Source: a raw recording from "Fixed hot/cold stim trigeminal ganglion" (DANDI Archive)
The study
The authors image larvae by two-photon microscopy while flowing water is warmed and cooled in a fixed sequence, to ask how neurons respond to hot and cold. The trigeminal ganglion holds the head's somatosensory neurons; the study description also names the lateral hypothalamus.

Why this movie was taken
It is one of several planes (index 4) from fish 83, 6 days post fertilisation, nac -/-; Elavl3-H2B:GCaMP6s, each with its own run; not chosen for its content. The plane was aimed at the trigeminal ganglion, but neighbouring brain and ganglia may be included; no structure is labelled. Nuclear GCaMP6s (grey) brightens as calcium rises. 'vglut' in the file name may mean a second label. Single panel, 0-1073 s, 198 frames, each averaging 5.4 s, so brief events are blurred; 0.434 µm per pixel, fixed contrast, smoothed, no motion or bleaching correction. Sideways or depth shifts can mimic activity. Water: 24.6 °C at 0 s, 18.4 at 77 s, 25.4 at 114 s, 30.9 at 172 s, 28.7 at 194 s, 34.0 at 225 s, 31.9 at 320 s, about 18 from 412-498 s, about 25 from 542-626 s, 32.3 from 660-735 s, 24.2 at 867 s, about 18 from 922-969 s, 28.9 at 1019 s, 25.3 at 1051 s, 32.0 at 1073 s.

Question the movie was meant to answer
Does nuclear calcium signal change as the water warms or cools, and if so where and when?

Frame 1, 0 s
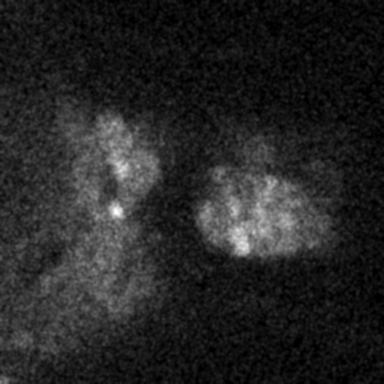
The trigeminal ganglion is the head's thermal and touch relay: each neuron sends one axon branch to free endings in the skin and another into the hindbrain. Temperature alters ion channel opening in those endings, and the resulting spikes let calcium into the cell body and, more slowly, the nucleus, where H2B-GCaMP6s reports it. In other work on larval zebrafish, TRPV1 contributes to heat sensing; the mammalian cold channel TRPM8 is absent from the zebrafish genome (PMC4614861), so cold signals must arise another way, perhaps partly as reduced firing in warm-driven cells. The coming cooling and warming steps test which cells prefer cold, heat or change itself.

The compact, sharply bounded oval cluster of closely packed nuclei is probably the ganglion. The more diffuse cell mass across the dark gap may be brain or another ganglion; nothing here settles either identity.

At 24.6 °C, before the first cooling, most nuclei in the oval share a moderate, uneven signal. A small group at its edge is brighter, as is one compact spot in the neighbouring mass, probably a single nucleus. These cells could be spontaneously active or simply carry more indicator or lie better in focus; one frame cannot tell, so this serves as the baseline.

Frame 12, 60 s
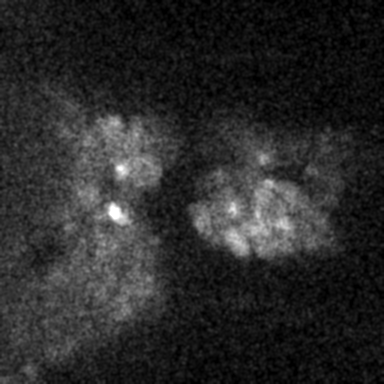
No clear cold response has emerged in the probable ganglion as the water heads from 24.6 °C toward 18.4 °C at 77 s. Most of its nuclei stay near their earlier signal, and the bright edge group neither rises nor falls steadily, which makes a strong, ganglion-wide calcium rise or drop unlikely so far.

In the neighbouring mass, the compact bright nucleus brightens within the first 11 s and then holds, while a second nucleus nearby becomes more distinct. Sustained firing could keep nuclear calcium high in this way, but single nuclei inside and beside the oval sharpen at the same time, so a small change in depth is at least as likely.

By 60 s, signal extends beside the brightest nucleus, perhaps from an adjacent cell. This could be an early cooling response, but the oval's outline and internal gaps change in the same frame, again suggesting tissue movement, possibly as the preparation cools. A signal that follows temperature in later steps would favour activity.

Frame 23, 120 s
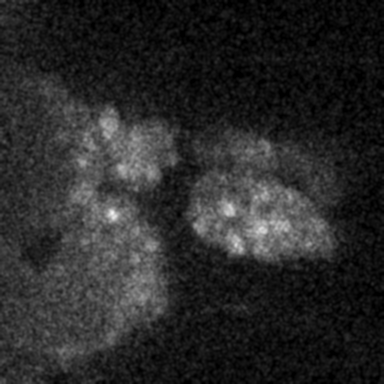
The brightest nucleus in the neighbouring mass stays high through the coldest water (18.4 °C at 77 s), still strong at 87 s, then fades between about 98 and 120 s as the water returns to about 25 °C. The second bright nucleus beside it also weakens. A cell that fires in the cold and falls silent on rewarming would behave this way, with nuclear calcium trailing its spikes.

Depth change explains the same interval at least as well. The probable ganglion regains a smooth, tapered outline, a diffuse layer of tissue appears alongside it, and the neighbouring mass broadens, so different cells are probably entering the plane. Thermal expansion of the preparation could link that movement to temperature, which means timing alone cannot identify a cold cell.

Within the ganglion, one interior nucleus becomes clearer by 109-120 s while the bright edge group softens. These small, opposite changes show no ganglion-wide response to either the cold or the rewarming.

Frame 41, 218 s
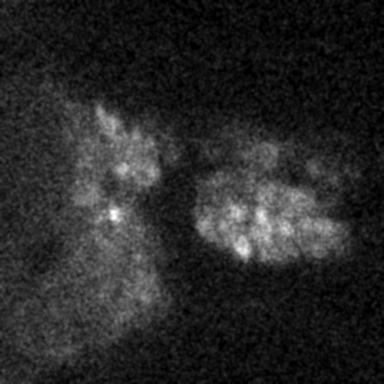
The probable ganglion shows no shared calcium rise as the water first warms to 30.9 °C at 172 s: its nuclei keep a patchy, moderate signal through 185 s. As the water heads from 28.7 °C toward 34.0 °C, the edge group sharpens by 202 s and brightens by 218 s, when a neighbouring interior group also brightens. Neurons with a high heat threshold could do this, but by 218 s the ganglion's smooth tapered end has become notched and lobed, so different cells have probably entered the plane.

The brightest nucleus in the neighbouring mass now argues against the cold-cell reading. It flares at 153 s during warming, nearly disappears by 185 s, and returns at 202-218 s in warm water. Each time it is bright, the mass around it is narrower and a second nucleus sharpens; when it fades, the mass broadens. Repeated depth movement explains this pairing best, although some real firing could be hidden within it.

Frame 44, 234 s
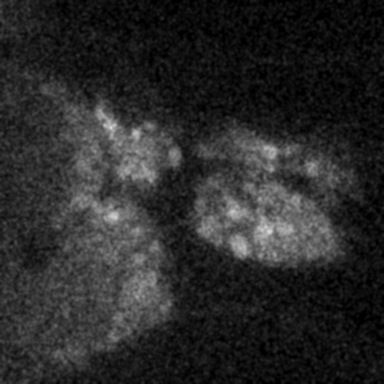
A sparse set of neurons in the probable ganglion flares together just as the water peaks at 34.0 °C. At 223 s the edge group, a blunt-end nucleus, two interior nuclei and some at the tapered end stand about 1.3 to 1.9 times above their level in the surrounding frames. The median signal across the ganglion rises only about a tenth, and neither the neighbouring mass nor the layer alongside steps up with it. By 229 s most of these nuclei have fallen back. Such a selective, cell-sized change fits a brief burst in heat-sensitive neurons, making it a good candidate heat response in scattered cells rather than the whole ganglion. The fall is quick for nuclear calcium, so a twitch, or touch input from a heat-evoked movement, remains possible.

A slower depth shift runs underneath. Through 229-234 s the ganglion's notched end becomes smooth again, nuclei in the tissue layer alongside sharpen, as does a round one on the neighbouring mass's facing edge, and that mass's brightest nucleus fades again. This gradual change explains those cells better than activity does, but not the one-frame flare. A repeat in warm water would strengthen the heat reading.

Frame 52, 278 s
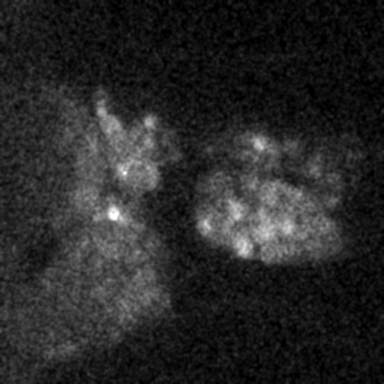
The probable ganglion shows no new shared calcium rise during the warm period after the 34.0 °C peak. Most of its interior nuclei and its bright edge group keep a similar, patchy signal. One nucleus at the blunt end, among those that rose at the peak, brightens at 261 s, weakens at 272 s and returns at 278 s. Intermittent firing of a heat-sensitive cell in steadily warm water could do this, though one cell is weak evidence.

In the layer alongside, one nucleus climbs from 234 s to a clear peak near 251 s, just after the hottest water, then falls by 267 s. A slow warm response is possible, but the whole layer is sharper at that time.

In the neighbouring mass, the brightest nucleus recovers gradually from about 256 s and is brightest at 278 s, while a nucleus across the cleft from it emerges over the same period. Both could be warm-active cells with slowly accumulating nuclear calcium. However, the round nucleus on the facing edge fades, the mass's lower part loses detail, and the layer beside the ganglion thins as the ganglion's edge becomes notched again. This repeats the earlier pairing of brightness with anatomy, so slow depth drift back toward the 202-223 s plane is the likelier cause.

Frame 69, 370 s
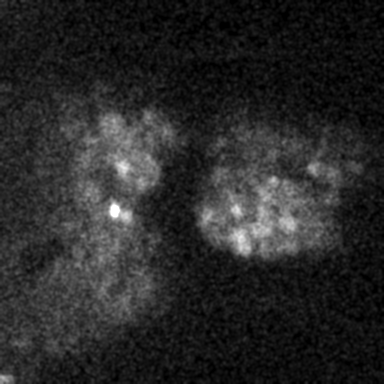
The probable ganglion's heat candidates fire again while the water is still warm. At 283 s, at about 32 °C, the edge group, the blunt-end nucleus and interior nuclei rise together to about 1.4-1.9 times their surrounding level, fall by 289 s and return more weakly at 294 s. They are largely the cells that flared at 223 s, and the mass and layer do not step up with them. Recurrence of the same sparse set points to bursts of calcium activity in hot water, from thermal drive or from touch input during heat-evoked movement. Early cooling brings only a weak rise at the blunt end near 343 s, with the water still about 29 °C, and no shared response.

In the neighbouring mass, the brightest nucleus strengthens as the water begins cooling from 31.9 °C at 320 s toward about 18 °C by 412 s. It looks largest at 354-370 s, when an adjacent nucleus also separates from it. A similar pairing appeared around 60 s during the first cooling, so a cell active during cooling remains possible. However, its signal is already near the top of the recorded range, and the mass's lower part dims and narrows as its pointed tip blurs away, repeating the link with depth. This cell also flared during warming at 153 s.

In the layer alongside, one nucleus fades by 310 s, before this cooling, while another is clearest at 338 s and softens by 370 s, as cells moving through focus might.

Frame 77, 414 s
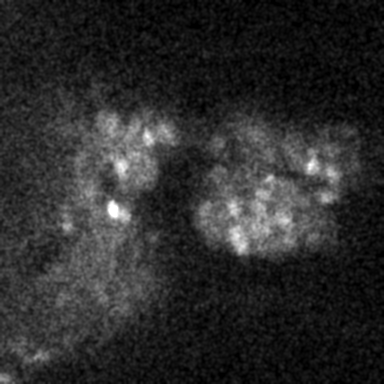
Neurons in the tissue layer beside the probable ganglion brighten as the water approaches and reaches about 18 °C, the best candidate cold response so far. Near the ganglion's tapered end, one nucleus brightens from 381-387 s, is strong by 392-398 s and peaks near 414 s. Two neighbours follow, and all three stand out at 414 s. Cold-driven firing that builds up nuclear calcium would produce this staggered rise. New nuclei appear at the same time in the upper lobe and along the far side of the neighbouring mass.

The plane's depth, judged against other planes of the same fish, changes little during this rise, and in a second plane layer and lobe nuclei also climb to a peak as the water reaches about 18 °C. Movement, including the few-pixel sideways drift seen here, is therefore a weaker rival than in the warming steps, though it cannot be excluded for each cell.

The ganglion itself shows no shared rise: its edge group stays bright, while nuclei at the blunt end and in the interior soften. The neighbouring mass's bright pair also stays high, compatible with cold activity but already present before the coldest water. How the new nuclei behave through the hold and on rewarming will show whether they encode cold itself or the cooling.

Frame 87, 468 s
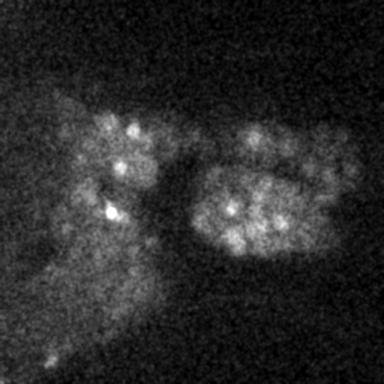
The three candidate cold cells in the tissue layer beside the probable ganglion do not keep their calcium signal while the water stays near 18 °C. They still stand out at 425-430 s, weaken by 441 s and have largely merged with their surroundings by 458-468 s. This argues against sustained cold firing and suits neurons that respond to cooling and then adapt. Another plane of the same fish shows the layer's signal roughly halving over the same minute at constant temperature while the brain outline holds, which supports adaptation over drift.

The upper lobe of the neighbouring mass exchanges one bright nucleus for another: the first peaks near 419 s and declines, while its neighbour climbs steadily to near its maximum by 452-463 s. Early, adapting and late, sustained cold cells could lie side by side here. Some residual depth change remains possible, since a nucleus farther along the layer emerges as the first three fade.

Within the ganglion, one interior nucleus sharpens while the edge group softens, again without a shared cold response.

The neighbouring mass's brightest nucleus stays high, as a tonic cold cell might. Its pointed upper tip also returns by 468 s without the nucleus fading, which loosens the earlier link between brightness and anatomy. Its flare during warming still counts against cold selectivity; rewarming after 498 s is the next test.

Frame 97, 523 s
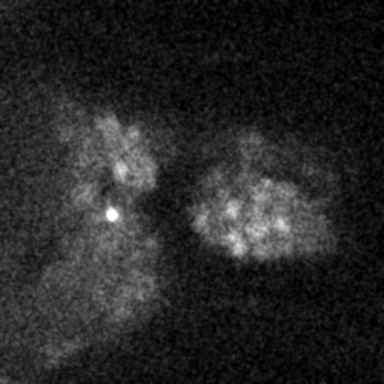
One neuron in the upper lobe of the neighbouring mass holds its signal through the 18 °C hold and loses it on rewarming. It stays near its maximum to about 496 s, drops by 507 s, just after the water begins to warm at 498 s, and is nearly lost by 523 s. A cell firing tonically in the cold, with nuclear calcium decaying once firing stops, would behave this way. The plane's depth changes little over this interval, so movement explains the timing less well than calcium does.

Other cells fade too: nuclei in the layer beside the ganglion, the brightest nucleus's neighbour and the spot at the mass's far lower end. The layer already weakens by 496 s, before rewarming, so those cells adapt or drift rather than switch off with warming, and the lobe also narrows late in the interval. The loss is therefore not confined to one cold-selective group.

The brightest nucleus stays high at 523 s, which weakens a tonic cold role, though warming is incomplete. The ganglion's edge group and interior nuclei also persist, with no shared response.

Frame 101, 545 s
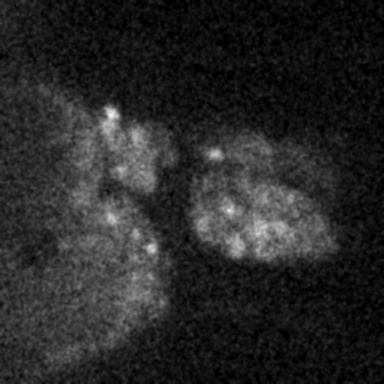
Many neurons in the neighbouring mass fire together at 534 s, as the water rewarms through about 24 °C. One nucleus on the mass's facing edge rises from dim to very bright, about fivefold, and an arc of nuclei along the lower margin and others deeper inside brighten two- to fourfold in the same frame. The facing-edge nucleus falls by about half by 539 s and is near baseline by 545 s; most others are nearly gone by 539 s. The probable ganglion does not step up with them and the mass's brightest nucleus barely changes, so a synchronous burst, perhaps tied to a swim or a startle, is likelier than a sudden depth jump. The fast decay and a gradual depth shift starting now leave some doubt, and nothing here shows that warming triggered it.

The mass's brightest nucleus fades steadily from 528 to 545 s, as it did late in the rewarming at 98-120 s. The same anatomy returns too, with a smooth, tapered ganglion, a fuller layer alongside and a broader mass, so depth movement linked to warming is the likelier cause of that fading.

One nucleus in the layer near the ganglion's blunt end and another at the upper lobe's tip brighten through 545 s. They are candidate rewarming responses, to be tested during the 25 °C hold. The ganglion again shows no shared response as the water reaches about 25 °C.

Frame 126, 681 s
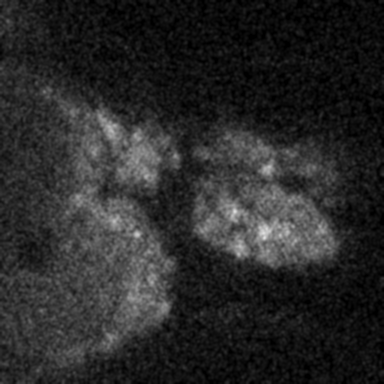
The probable ganglion shows no shared heat response yet in this second warm hold. About 20 s into 32.3 °C, the edge group is softer than at 610 s, and the brief bursts seen in the earlier hot water have not recurred so far. Those bursts came at irregular intervals, so their absence here does not exclude heat-sensitive cells. One interior nucleus stands out at 681 s, as does a nucleus in the layer alongside. Both could be heat-activated, but the whole layer gains definition with them, pointing to a depth shift.

The two candidate rewarming cells fade during the 25 °C hold: the layer nucleus is gone by 566 s and the lobe-tip nucleus dims more gradually. Adapting responses to warming would do this, as would movement.

The neighbouring mass's brightest nucleus recovers at stable 25 °C, stays high to about 648 s as warming begins, then is nearly lost by 681 s. That counts further against cold selectivity. A nucleus across the cleft rises and falls with it while the layer thins and returns, again favouring drift, though shared spontaneous activity could contribute.

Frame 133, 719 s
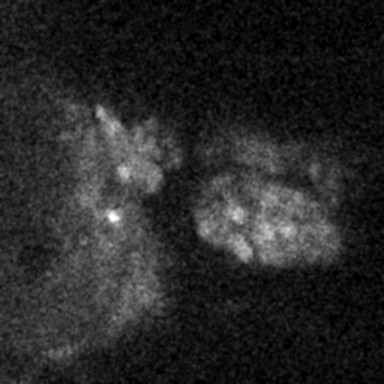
The probable ganglion still shows no shared heat response while the water holds at 32.3 °C. Its interior nucleus persists and the edge group becomes more distinct from 686 s, but a notch opens beside that group by 719 s, so focus may explain the sharpening. The candidate heat-activated nucleus in the layer alongside stays bright to about 697 s, then fades to near its surroundings by 714-719 s. An adapting heat neuron could do this, although the layer dims with it.

The neighbouring mass's brightest nucleus climbs steadily from 692 to 719 s, and the nucleus across the cleft emerges by 708 s, all at constant temperature. Similar fading around warming, then recovery, occurred near 34 and 25 °C. Cells transiently suppressed by warming could produce it, but the mass again narrows and loses its sharp facing edge as they brighten. Slow mechanical relaxation after each thermal step is therefore probably the main cause, and a tonic cold role looks weaker still.

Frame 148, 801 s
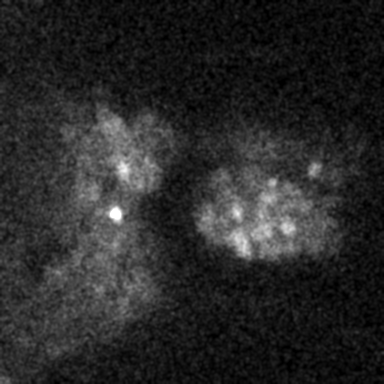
The probable ganglion's heat-linked neurons burst twice more, once in the 32.3 °C hold and once as cooling begins. At 724 s the edge group, a blunt-end nucleus and two interior nuclei rise together to about 1.4-2.0 times their surrounding level. At 763 s, at about 30 °C, the edge group, the blunt-end nucleus and an interior one rise again, to about 1.7-2.2 times, and each time they return near baseline in the next frame. The ganglion's outline and the neighbouring mass barely change, so brief firing is likelier than a depth shift. Largely the same cells flared at 223 and 283 s, also in hot water, which makes heat a plausible trigger, directly or through touch input from heat-evoked movement. The irregular timing suggests heat permits or raises the chance of bursts rather than driving a steady response.

A nucleus in the layer alongside rises more gradually, from about 735 s to a peak at 763-768 s, and fades by 779 s, perhaps a separate response.

From 773 to 801 s, the mass's brightest nucleus strengthens while its pointed tip blurs, the layer dims and the ganglion's nuclei separate. This repeats 338-370 s, during the previous cooling from warm water, so cooling-linked movement probably contributes, although cooling-driven activity remains possible.

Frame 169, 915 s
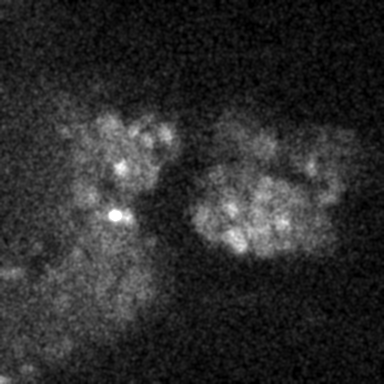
As the water falls from 24.2 °C at 867 s toward about 18 °C, neurons outside the probable ganglion brighten much as they did in the earlier deep cooling. Little emerges before 877 s. Nuclei in the upper lobe of the neighbouring mass begin to appear by 893 s, and by 915 s several stand out there, with others in the layer near the ganglion's tapered end and one beside the mass's brightest nucleus. The recurrence near 18 °C, as at 392-414 s and in the same places, strengthens the link to temperature and suits neurons recruited only by stronger cold.

The plane's depth, judged against other planes of this fish, stays nearly constant from 866 to 915 s, so cold-driven activity is now the better explanation. Small local shifts remain possible, because the layer and lobe gain definition together and the ganglion drifts slightly relative to the brightest nucleus. The layer nucleus that was bright at 801 s is lost by 817 s, well before the coldest water.

The ganglion's edge group and interior nuclei keep similar signals, so again there is no shared cold response. The brightest nucleus stays high throughout and does not track the deeper cold.

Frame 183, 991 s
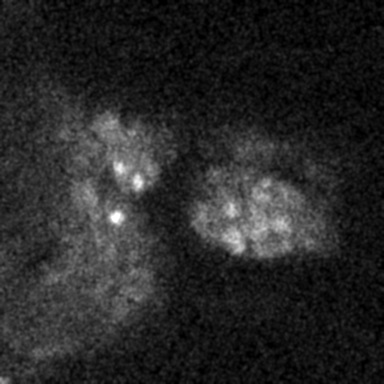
Neurons in the upper lobe of the neighbouring mass now give the strongest candidate cold response. One nucleus rises steeply from moderate at 915 s to its maximum by 931-953 s, during the 18 °C hold, and a neighbour rises with it. Both decline slowly by 964 s, fall further by 975-986 s, as the hold ends, and are lost by 991 s. Nuclei at the same places lit up and were lost around the earlier cold hold, and the plane's depth barely changes until the end of this one. Cold-driven firing with partial adaptation suits this sequence.

The layer nuclei near the probable ganglion's tapered end weaken from 953 s and vanish by 980-991 s, again adapting before the water warms. The ganglion's tapered end becomes smooth only late, so movement contributes mainly to the last frames.

At 931 s a nucleus on the lobe's inner flank jumps about fourfold and fades over some 15 s, while several cells deeper in the mass flicker for one frame. A brief shared burst could do this in steady cold, with no temperature step to explain it.

By 991 s, a nucleus on the lobe's facing edge doubles while the plane is still steady, so an early rewarming response is possible. The brightest nucleus softens only late and its neighbour fades. The ganglion's edge and interior nuclei show no shared change with cold or early rewarming.

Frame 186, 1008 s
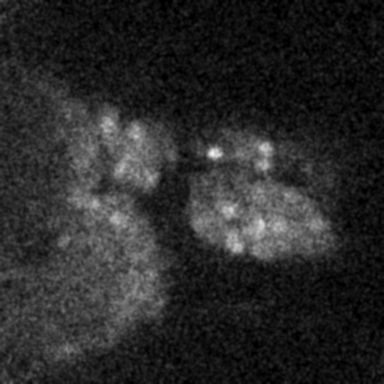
Rewarming again brings up neurons in the layer beside the probable ganglion and at the upper lobe's tip, as the water climbs toward 28.9 °C at 1019 s. A layer nucleus near the ganglion's blunt end is faint at 1002 s but the brightest in the plane by 1008 s, and two others farther along emerge with it. Nuclei in similar places brightened during the previous rewarming to 545 s, so warming-activated firing is a stronger candidate, especially for the blunt-end nucleus, which outshines its layer.

A depth shift clearly contributes: the layer sharpens, the neighbouring mass broadens and the ganglion's tapered end fills out. The mass's brightest nucleus fades from 1002 s in the same setting, as in earlier rewarmings. The lobe's facing-edge nucleus peaks near 997 s, before most of this shift, and is nearly lost by 1008 s. A brief response early in rewarming could produce that, but not a sustained one.

The ganglion shows only small, mixed changes, with no shared warming response.

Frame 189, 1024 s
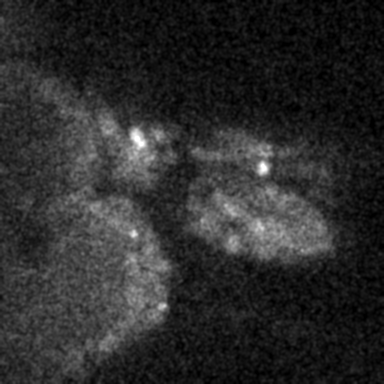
The layer beside the probable ganglion hands its signal from cell to cell as the water reaches 28.9 °C at 1019 s. The blunt-end nucleus dims steadily from 1008 s and is lost by 1024 s. Of the pair farther along, the outer nucleus peaks around 1013 s and then fades, while the one nearer the ganglion brightens to its highest at 1024 s. Neurons responding briefly at different warming thresholds could do this, but so could a plane sweeping through successive cells. The blunt-end cell's loss before the temperature peak argues against sustained warm firing.

The upper lobe now holds the strongest candidate: one nucleus climbs throughout while its tip neighbour dims. In the neighbouring mass, the usual brightest nucleus is lost, and compact spots emerge on the facing edge and lower margin. Unlike the one-frame burst of 534 s in the same region, they persist from frame to frame while the plane is furthest from its starting depth, which favours movement.

The ganglion's edge group dims and interior gaps open, with no shared warming response.

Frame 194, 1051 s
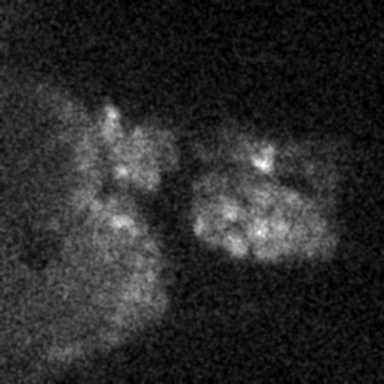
The upper-lobe neuron that climbed during warming loses its signal as the water cools from 28.9 °C at 1019 s to 25.3 °C at 1051 s. It falls steadily from 1024 s and merges with its surroundings by 1046 s, as a brief warm response would. The lobe's tip nucleus does the reverse, rising to its brightest around 1040-1046 s and softening by 1051 s, so it could be responding to cooling, although the lobe's internal pattern changes at the same time.

In the layer beside the probable ganglion, the remaining bright nucleus dims, recovers, dims and recovers again between successive frames during cooling, which suggests a cell crossing the edge of focus more than steady thermal drive.

Within the ganglion, blunt-end and interior nuclei separate and brighten from 1040 s. Cooling-driven activity is possible, but the layer thins, the facing-edge and lower-margin spots of the neighbouring mass fade, and other nuclei emerge by 1051 s. The ganglion's nuclei also separated while the layer dimmed during cooling at 773-801 s, so thermal movement is likelier.

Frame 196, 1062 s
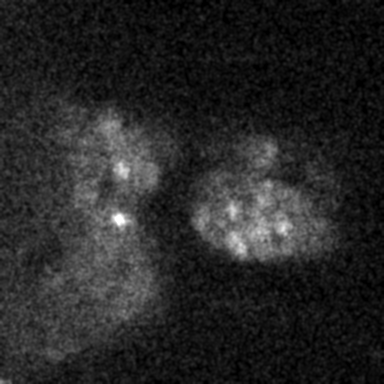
The brightest nucleus in the neighbouring mass regains its signal just as the water turns from cooling to warming (25.3 °C at 1051 s, 32.0 °C by 1073 s). It grows from a dull patch into a compact, intense spot by 1062 s, and the nucleus across the cleft strengthens with it. Warm-driven firing could do this, but the cell faded during most earlier warmings, though it flared at 153 s. Its mass narrows and its lower part dims at the same time, so depth movement, perhaps lagging the cooling that just ended, is likelier.

The last bright nucleus in the layer beside the probable ganglion fades over both steps, as does the lobe's tip nucleus. That suits cells falling silent when cooling stops, but the layer thins with them, again favouring movement.

In the ganglion, one interior nucleus toward the tapered end sharpens while its neighbour softens and the edge group persists. No shared response to early rewarming is visible.

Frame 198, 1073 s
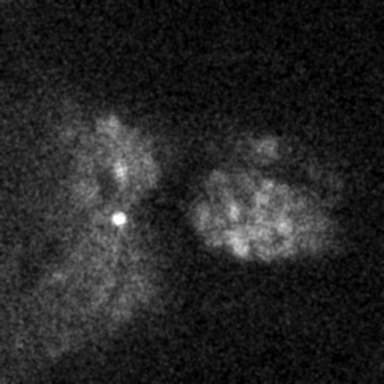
The probable ganglion shows no shared heat response as the water reaches 32.0 °C. Its edge group stays bright without flaring as it did in the earlier hot water, while the interior nucleus toward the tapered end softens from 1068 s. At the same time a nucleus emerges at the blunt end's upper margin and interior gaps open, so different cells are probably entering focus. A delayed response cannot be excluded, because the water has only just become hot when the recording ends.

The neighbouring mass's brightest nucleus becomes rounder and more intense by 1073 s. Warm-driven firing could contribute, but the mass's lower part and facing edge keep dimming, which again fits a depth shift. The nucleus across the cleft fades as this one strengthens, so their earlier pairing is not fixed.

Across the run, no sustained ganglion-wide thermal response appears. Instead, a recurring sparse set of its neurons burst together at 223, 283, 724 and 763 s, each time in water of about 30 °C or more. Heat, or movement that heat evokes, is the likely trigger. Nuclei of the upper lobe and layer are the best cold candidates, having brightened near 18 °C in both deep coolings.

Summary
Trigeminal neurons sense temperature at free endings in head skin and relay it to the hindbrain. Their spikes raise calcium, which nuclear GCaMP6s reports with a lag. Most nuclei of the probable ganglion, a compact oval, kept a patchy, moderate signal throughout. A sparse, largely recurring set within it (edge group, blunt-end nucleus, interior nuclei) burst together at 223, 283, 724 and 763 s, roughly 1.3 to 2.2 times above surrounding frames, always in water of about 30 °C or more.

Nuclei outside it responded differently. Cells in the adjacent layer and the neighbouring mass's upper lobe brightened near 18 °C in both deep coolings; the layer cells faded within about a minute, while lobe cells lasted longer and were lost on rewarming. Others rose late in rewarming (545, 1008-1024 s). Many cells of the mass fired together for one frame at 534 s, with fewer at 931 s.

Depth movement also matters. Compared with other planes of this fish, the imaged depth shifted after each warming and relaxed afterwards, and the mass's brightest nucleus followed that shift closely.

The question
Yes, in part. In the probable ganglion, heat (about 30-34 °C) is accompanied by brief, sparse bursts, not a sustained or ganglion-wide rise. They do not follow every warming: none appeared at the first peak of 30.9 °C, at 28.9 °C, or by 32.0 °C at the end. Most similar flares in three other planes of the same fish also fall in warm water; one plane has exceptions, including an event during the first cooling. Whether heat drives the cells directly or through evoked movement and touch is not shown. No shared cold response appears in the ganglion. Outside it, layer cells (about 387-458 s and again near 915-953 s) and upper-lobe cells (about 398-507 and 915-986 s) are good cold candidates: they recurred, depth was fairly steady, and a second plane shows the same timing. Rewarming candidates remain confounded with movement.

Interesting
1. The same ganglion neurons burst together at irregular times during hot water. They might share a skin territory, a heat threshold, or touch input when the fish struggles. I am fairly confident this is activity linked to warmth, less so about its cause, because each burst lasts about one frame. Faster imaging with tail recording, repeated heating and TRPV1 loss could test it.

2. A nucleus on the lobe's facing edge doubles between 986 and 991 s, peaks near 997 s and is nearly lost by 1008 s, with most of the depth shift still to come. It may fire transiently in early rewarming. Confidence is moderate. Repeated rewarming with volumetric imaging and a calcium-insensitive nuclear marker would separate firing from focus.

3. Two neighbouring upper-lobe cells differ in the first cold hold: one peaks near 419 s and declines, the other climbs to a plateau that lasts until rewarming. They could signal cooling and steady cold separately. Confidence is low to moderate, since in the second hold both rise together. Longer cold holds and different cooling rates would test it.

